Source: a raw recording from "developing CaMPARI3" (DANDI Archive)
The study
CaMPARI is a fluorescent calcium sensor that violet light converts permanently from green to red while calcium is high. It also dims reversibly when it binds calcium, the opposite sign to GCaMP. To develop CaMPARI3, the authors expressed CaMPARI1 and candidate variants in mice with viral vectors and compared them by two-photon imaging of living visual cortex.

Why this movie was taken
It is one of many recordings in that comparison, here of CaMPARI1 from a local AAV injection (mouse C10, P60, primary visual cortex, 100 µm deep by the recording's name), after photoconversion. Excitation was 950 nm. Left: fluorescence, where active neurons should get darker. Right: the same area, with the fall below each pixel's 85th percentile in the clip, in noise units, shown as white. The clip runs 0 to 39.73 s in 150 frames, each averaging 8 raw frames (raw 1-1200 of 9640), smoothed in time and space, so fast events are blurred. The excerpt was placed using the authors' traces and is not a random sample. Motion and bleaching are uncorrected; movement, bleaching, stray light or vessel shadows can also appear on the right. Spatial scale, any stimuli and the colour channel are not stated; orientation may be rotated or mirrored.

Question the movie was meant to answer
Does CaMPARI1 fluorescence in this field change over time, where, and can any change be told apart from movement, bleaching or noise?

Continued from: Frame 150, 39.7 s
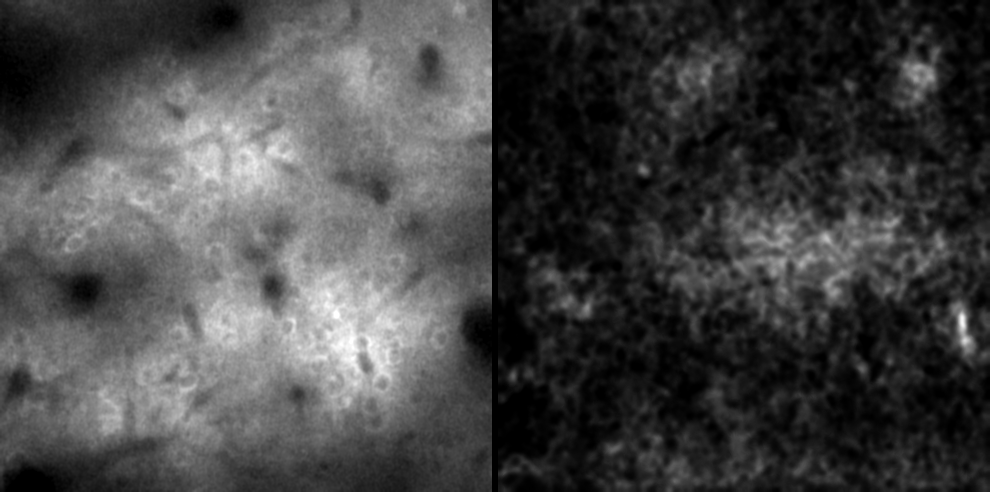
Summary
Layer 2/3 neurons (depth inferred from 100 µm) express CaMPARI1 in their cytoplasm, so many cell bodies appear as rings amid bright neuropil. Spikes admit calcium, which dims the sensor; clearance restores brightness.

Compact falls come and go, about 7-22% relative to their surroundings. One neuron dims from about 2 s, peaks at 3.7 s, dips again near 5.5 s and recovers by about 8.5 s. At about 8.3 s several sites start together; the strongest, a ring at the edge of the clustered cells, is deepest at 9.6 s and nearly recovered by 16 s. Two other neurons dim together weakly at 14-17 s and strongly from 20.3 s, recovering mostly by 27 s. A site among the clustered rings dims at 33-38 s. These probably report calcium rises in neurons or their processes.

The whole field also steps down near 8.3, 20.3 and 32.3 s, the first partly recovering by 17 s. Separately, a band of tissue dims from about 2.5 s together with tissue along the vessel at the field's edge, is established by about 10 s and stays about 11-13% below the rest of the tissue.

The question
Yes for the compact events. CaMPARI1 fluorescence falls and recovers at cell-sized sites (for example 3.7, 9.6, 21-23 and 35.5 s), some of them rings whose rims visibly darken and return. Sideways drift is very small and ring contrast steady, so movement, bleaching and noise are poor explanations.

The field-wide steps are real and start with some compact events. They fit shared neural input, but overlying blood can add to them. The band is real but probably not neuronal: cells and haze within it fade by about the same fraction, as under a shadow, and vessel margins change with it. Bleaching may add a small slow decline. One selected clip cannot give activity rates or compare sensors.

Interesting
1. Field-wide dips come 12 s apart, and in four companion recordings they recur every 12 s at nearly the same time after the recording starts. A scheduled visual stimulus is the likely cause, though none is recorded in the file. Confidence is high for the regularity, moderate for the cause. The stimulus log, or recording in darkness, would test it.

2. The same two separated neurons dim together twice (14-17 s and 20.3-26 s), the first time outside the 12 s schedule. They may share input. Confidence is low to moderate. Longer recordings could test whether they fire together beyond chance and beyond any stimulus.

3. The band appears to be a vessel shadow that grew within 10 s and persisted, while the edge vessel's margin moved outward and the far vessel's dark core widened by about a tenth. In V1 expressing GFP, vascular changes alone can alter apparent two-photon fluorescence (PMC12119086). Confidence is moderate. A vascular dye and a calcium-insensitive co-expressed fluorophore would separate widening, displacement and calcium.

